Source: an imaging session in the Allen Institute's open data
# When a steady rhythm stops, nearly a quarter of the cells in two visual areas fire into the pause

For 27 minutes a running mouse watched the same striped pattern appear every 0.7 seconds. Now and then the pattern came late or not at all, and the screen stayed grey for a second. Nothing on the screen changed during that second, yet nearly a quarter of the recorded neurons became steadily more active. In the higher visual area LM, the population ended the pause about as active as an ordinary repeat of the pattern made it.

The same second of grey drew only about a third of this rise from these cells when the pattern came at irregular times, or when its direction kept changing. The visual system was therefore carrying a record of recent stimulation. Whether that record is expectation or slow adaptation remains open.

## The circuit and the experiment

Primary visual cortex (V1) receives the eye's signals through the thalamus, mainly in layer 4, and passes them to layers 2/3 and 5. The neighbouring lateromedial area (LM) receives much of its input from V1 and sends feedback to it. Layer 1, at the surface, holds a few inhibitory neurons among long-range axons.

In this Allen Institute OpenScope session, a four-month-old male mouse expressed the calcium indicator jGCaMP8s in the cell bodies of excitatory and inhibitory neurons alike. Both areas were imaged together, 9.5 times a second, at about 50, 155, 310 and 410 µm deep. These depths correspond roughly to layer 1 and its lower border, layer 2/3, layer 4 and upper layer 5. There were 2,108 cells, 1,077 in V1 and 1,031 in LM. Activity is given as the percentage change in fluorescence (% ΔF/F), an indirect measure of firing.

The mouse had no task. It saw drifting gratings, each lasting 0.37 s, in three settings:

- The **steady block** repeated one grating 2,239 times with 0.33 s of grey in between. About 6% of intervals broke the rhythm: the pause was cut to 0.13 s or stretched to 0.48 s or 1 s, or a grating was left out, which also gave about 1 s of grey.
- The **mixed block**, six minutes long and shown both before and after the steady block, kept the same beat but shuffled 14 directions of drift and a stationary grating. It had occasional omissions, though none followed the steady block's grating.
- The **irregular block**, six minutes long and shown later, used the steady block's grating with unpredictable pauses averaging 0.83 s.

The cells were ordinary visual neurons. Their response to a grating reached half its height in 0.12 to 0.15 s, 69% were tuned for direction or orientation, and at least 90% at each depth below the surface responded repeatably to a film. The mouse was a tireless runner, moving for 94% of the session at a median 33 cm/s. Nearly everything below describes cortex during locomotion.

## 1. Many cells ramp up when the grating fails to come

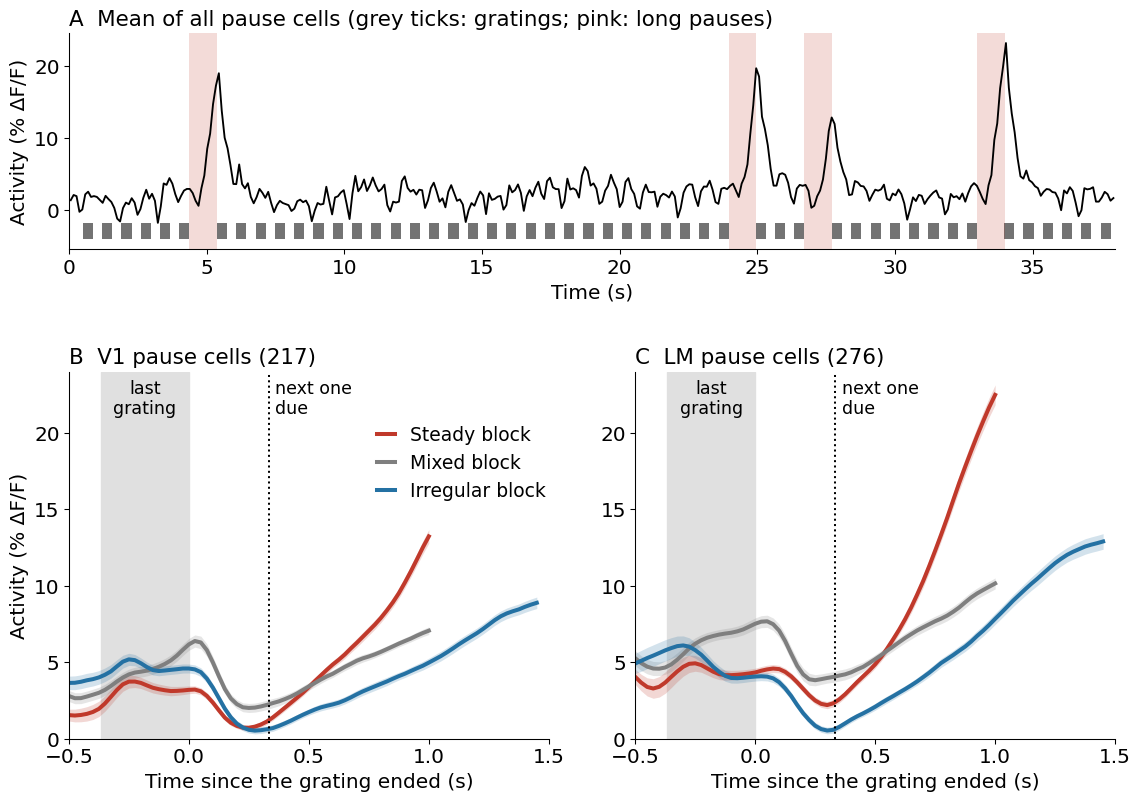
During the 68 usable long pauses of the steady block, 493 cells (23%) reliably increased their activity. I call them pause cells. They made up 20% of V1 and 27% of LM and occurred at every depth. Randomly chosen moments yielded no such cells. Their joint response was plain on single pauses (panel A), and late and omitted gratings had the same effect.

Their average activity dipped after the last grating, turned upward about 0.3 s into the pause, and kept climbing until a grating returned and cut it off. From early in the pause (0.3 to 0.5 s) to late (0.8 to 1.0 s), it rose by 12.2% ΔF/F, measured on pauses that played no part in picking the cells. The rise was 8.3% in V1 and 15.2% in LM, and it was largest in LM at 300 µm (19.8%). The median cell rose by 6.8%, while 41 cells exceeded 30%. The signal belonged to the cell bodies, whose raw brightness rose about eight times as much as that of the surrounding tissue.

Averaged over all cells, LM activity at the end of the pause matched or exceeded its peak during an ordinary repeat at all four depths, although other directions drove deep LM much harder. In V1 the pause matched a repeat only at the surface. The two areas varied together from pause to pause (correlation 0.60). The larger LM response could mean that LM amplifies the signal or feeds it back to V1, but these recordings cannot show which area leads.

Ramps during omitted images are well known in VIP interneurons, which inhibit other inhibitory cells (Garrett and colleagues, 2020, eLife). VIP cells are only a few percent of cortical neurons, so the pause cells here probably include many excitatory cells.

## 2. Steady repetition makes the ramp steeper

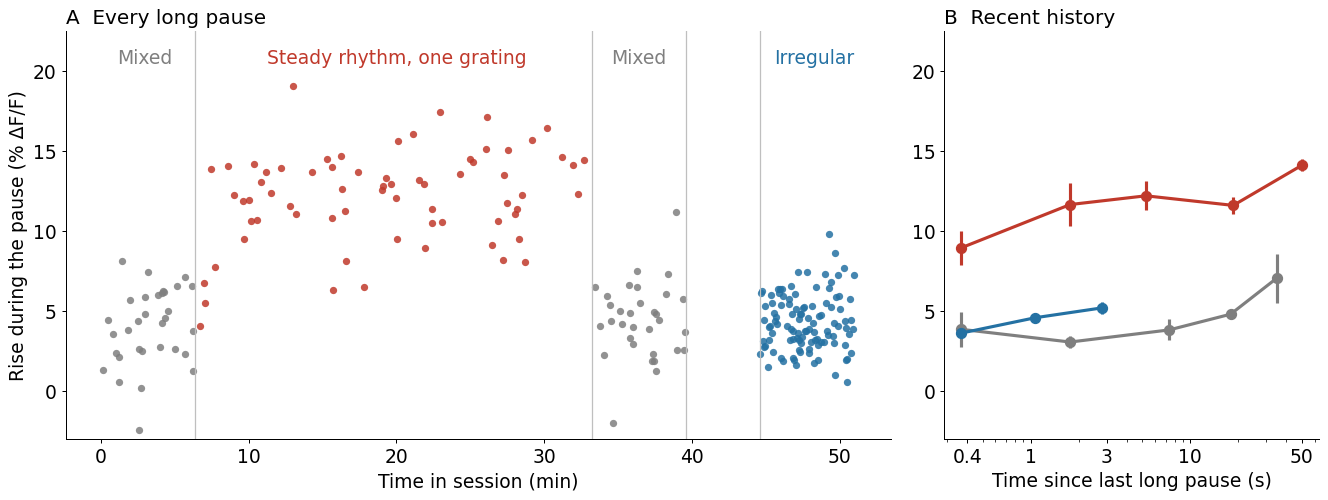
Over the same stretch of grey, the pause cells rose by only 4.3% ΔF/F in the irregular block. They rose by 4.0% in the mixed block before the steady block and 4.4% in the one after it, so slow drift of the recording does not explain the contrast. Of the 493 cells, 280 responded significantly more in the steady block than in the irregular block, and 7 responded less.

Ramps also occurred elsewhere: in 15% of all cells in the irregular block, and 11% in the mixed blocks. Cells picked for their ramps in the irregular block still rose more in the steady one (12.4% against 8.7%). Those picked in the mixed blocks rose about equally there and in the steady block (12.7% and 11.8%), so the setting partly decides which cells ramp. All 2,108 cells together rose by 1.7% in the steady block, against −0.1% in the irregular block and 0.2% in the mixed blocks.

The large response seems to have needed time to develop. The first three long pauses, 22 to 41 s into the steady block, gave rises of 4.1%, 6.7% and 5.5%, much as in the mixed block. The fourth, at 66 s, gave 13.9%, but the fifth only about 8%. From about two minutes onward the response averaged 12.5% and did not wear off. With so few early pauses, one to two minutes is only a rough estimate of the build-up.

A shorter memory acted on top of this (panel B). The four long pauses separated from the previous one by a single grating gave 9.0%, whereas those that followed more than 40 s without a long pause gave 14.2%. Long pauses were frequent in the irregular block, but this accounts for little of the contrast. Steady-block pauses within 5 s of another still gave 10.8%.

The rhythm did not seem to set the ramp's start. Activity turned upward at 0.3 s, just as the next grating was due, but it did the same in the irregular block, where pauses were usually much longer. There the ramp was shallower, taking 0.98 s to gain 5% ΔF/F against 0.68 s. Even after 1.5 s it stood at only two thirds of the steady block's 1 s height.

The circuit could have learned how long a pause usually lasts, so that it responds more strongly once that time has passed. Alternatively, dense repetition of one grating could slowly shift the balance of excitation and inhibition, so that cells rebound harder when it stops. The grating filled 51% of the steady block but only 31% of the irregular block, so predictability and sheer exposure changed together. Huang and colleagues (2026, Science Advances) compared fixed and jittered intervals with the same average length in mouse visual and parietal cortex. They found no difference in responses to deviant intervals, which makes exposure a serious rival here.

## 3. Some pause cells escape suppression, and others join late

Pause cells were not a special class that signals only absence. They were as often tuned as other cells (69%), and 28% were driven by the repeated grating itself.

Another 158 of them (32%) were suppressed by that grating, relative to their activity at the end of long pauses. These began to recover early, were halfway up their ramp 0.68 s into the pause, and ramped in every setting. The steady block doubled their rise, from 10.3% to 20.8% ΔF/F. Release from grating-driven inhibition is the simplest account of them.

The remaining 335 stayed low until about 0.55 s, roughly 0.2 s after the missing grating should have appeared, and were halfway up at 0.83 s. They rose by 8.1% in the steady block but only 1.5% in the irregular block. If any cells here report a broken expectation, these are the best candidates, although the two groups are probably ends of a continuum.

The pause response did not look like a replay of the missing grating. About 13% of cells that preferred the repeated direction were pause cells, against 24% of those preferring roughly perpendicular directions and 28% of those preferring the opposite one. Much of this bias probably reflects fading calcium that masks a ramp: in firing inferred from the calcium signals, the shares were 14%, 17% and 18%. Across cells, the extra pause activity of the steady block correlated at no more than 0.16 with the response to any drifting grating, and at no more than 0.08 with the response to a stationary one. The best match was the opposite direction, a faint hint of a motion aftereffect. A broad release of cells of every preference fits better than a phantom image.

## 4. A mistimed grating draws no special response

If the circuit signalled timing errors in general, a grating that arrives early should stand out when earliness is rare. It did not. After a pause of only 0.13 s, population activity was 0.8% ΔF/F higher than after an ordinary pause, in both the steady and the irregular block. Calcium left over from the previous grating probably explains much of that. No single cell showed a reliably different effect of earliness between the blocks, though 33 and 37 early gratings would not reveal small differences.

Late gratings told the same story, apart from a brief spill-over of the ramp. After a 1 s pause, the inferred firing of grating-driven V1 cells was 31% greater than after a 0.33 s pause in the steady block. It was 28% greater in the irregular block, where lateness was no surprise. In LM the gains were 3% and 15%, so the surprising case gave the smaller one.

The previous interval thus changes the next response, most clearly in V1, in the way expected if synapses and cells simply recover with rest. This weighs against a general detector of timing errors.

## 5. Some surface cells mark the grating's end, and deep LM is often suppressed

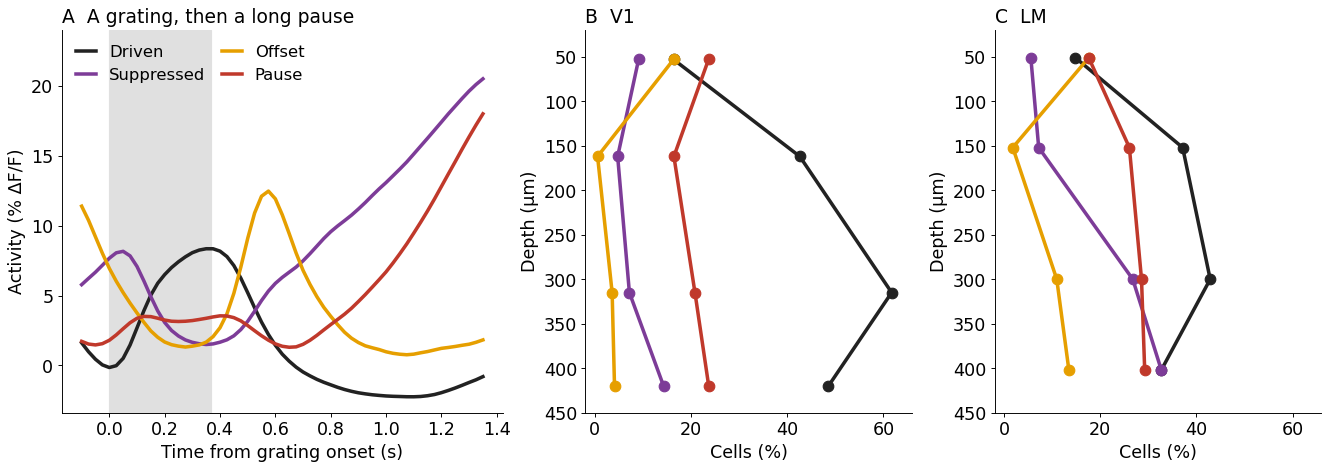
The repeated grating drove 43%, 62% and 49% of V1 cells at the three lower depths, with the peak where thalamic input arrives. Near the surface it drove only 16% in V1 and 15% in LM. (The groups in the figure can overlap.)

Surface cells were just as likely to respond when the grating disappeared. A brief offset burst, peaking about 0.22 s after the grating ended, occurred in 9 of 55 surface cells in V1 (16%) and 19 of 108 in LM (18%). Only 100 µm deeper, the shares were 0.6% and 1.8%. The burst was about the same size whether the coming pause was short, normal or long, and whether the rhythm was steady or irregular. In 25 of these 28 cells it was larger in the steady block than after the identical grating in the mixed block (medians 4.6% and 1.2% ΔF/F). Yet it did not need repetition: brief blanks in a separate, gapless stream of changing gratings drew a burst of 6.5%.

Their position suggests that many are layer 1 interneurons, although the LM plane probably grazes layer 2. One guess is that they inhibit the dendrites below them at the end of each grating and so help to quieten the gap.

Deep LM had its own profile. The grating suppressed 27% of cells at 300 µm and 33% at 402 µm, against 7% and 14% at similar depths in V1. Offset bursts were also fairly common there (11% and 13%, against about 4% in V1). Even before the steady block, deep LM responded about half as strongly to the direction that would be repeated as to the others, whereas V1 responded about equally. This could be a built-in bias or a trace of earlier sessions. LM's receptive fields shifted by about 40° from top to bottom, so its planes did not sample a single column.

## 6. V1's response sharpened over two thousand repeats

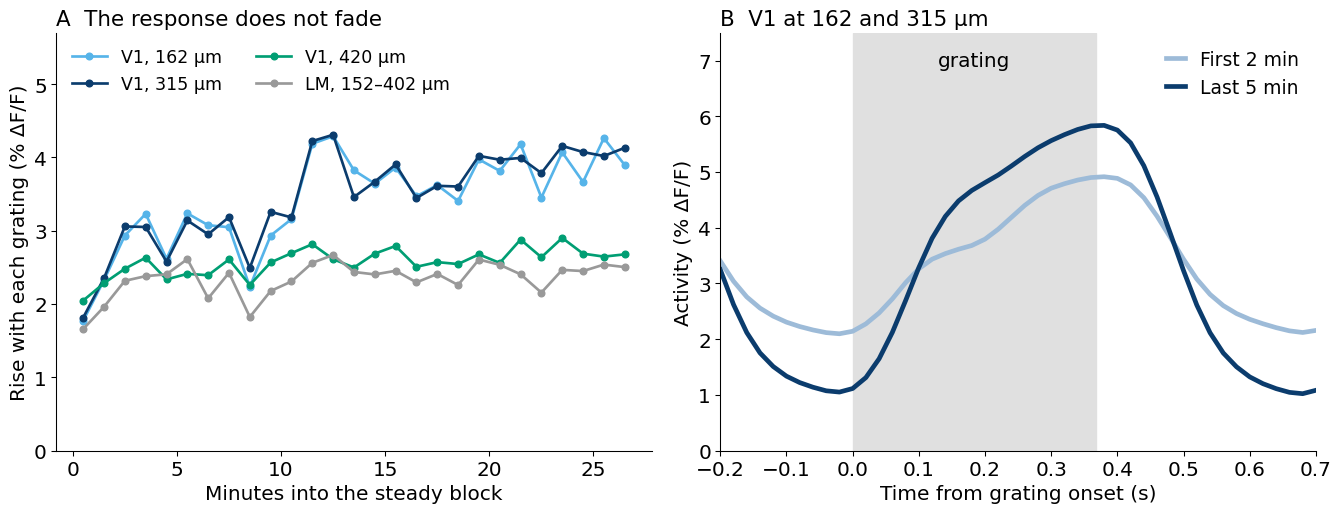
Repetition usually weakens cortical responses. Layer 4 cell bodies, for example, adapt strongly within a session to a familiar reversing grating (Kim and colleagues, 2020, Frontiers in Cellular Neuroscience). Here the rise with each grating grew in V1 at 162 and 315 µm, from 2.1% ΔF/F in the first two minutes to 3.9% in the last five. Those first minutes were a low point: the same grating had given about 2.8% in the preceding mixed block, so the net gain was roughly 40%. Among grating-driven cells at those depths, 143 of 364 strengthened during the block and 22 weakened. Growth was smaller in V1 at 420 µm (2.2% to 2.7%) and in LM below the surface (1.8% to 2.4%), where 64 cells strengthened and 54 weakened.

V1 did not become more active overall. Its average over a full cycle barely moved (3.5% to 3.6% ΔF/F), because the troughs deepened as the peaks grew. Inferred firing rose by 9% during gratings and fell by 28% between them. Activity became more tightly confined to the stimulus.

Running speed, pupil size and eye position did not account for the growth, and the tissue drifted less than 4 µm in depth. The change was only partly specific to the repeated grating. At 315 µm, the response to that grating grew by about 90% from the first mixed block to the second, against 33% for other directions. At 162 µm the gains were similar (26% and 20%). About half of the growth came as a step near the eleventh minute, so a change of brain state may matter as much as repetition.

Stronger inhibition just after each grating would explain the deeper troughs. This change outlasted the two-minute build-up of the pause response, so the two may be unrelated.

## 7. The mouse followed the beat but barely reacted when it broke

The gratings reached behaviour. Running speed swung by 1.2 cm/s with each cycle, peaking 0.57 s after grating onset, more than twice the largest swing that shuffled timing produced.

Long pauses brought no clear startle or arousal. One to three seconds after a pause began, pupil diameter had changed by −0.5 ± 0.4% (mean and standard error) and speed by at most about 2 cm/s. Behaviour was also similar during steady and irregular pauses: the mouse ran at 36 and 33 cm/s, and its pupil was 5% wider in the irregular block. Allowing for speed, acceleration, pupil and eye movement left the contrast between the blocks intact. Faster running in fact went with a smaller pause response, 10.8% ΔF/F in the fastest third of pauses against 13.3% in the slowest.

Behavioural state did matter to individual cells. Within the steady block, 26% grew more active as the mouse sped up and 34% less so. Surface cells leaned towards arousal: 38% in V1 and 32% in LM were more active when the pupil was wide, while only 9% and 4% were less active. That fits the dense neuromodulatory input to layer 1. The pause response itself, though, probably arises within the visual pathway, since no general alerting of the animal accompanied it.

## What this session adds

In this one mouse, a minute or two of one grating at one tempo changed what V1 and LM did when the grating stopped. Other work has found omission responses in V1 after days of training on a sequence (Knudstrup and colleagues, 2024, bioRxiv preprint). Here the enlarged response came and went within a single session, although the mouse may have seen this grating on earlier days.

My best guess is that repetition builds a slow, stimulus-specific adaptation, which each grating holds in check and a long pause uncovers. The ramp's fixed starting time favours this reading, as does the indifference to early gratings. The mixed block suggests that a regular beat alone is not enough, but an expectation of one particular grating would fail there too, and the late-starting cells leave room for one. An irregular block with the same average rate as the steady one would separate the two.

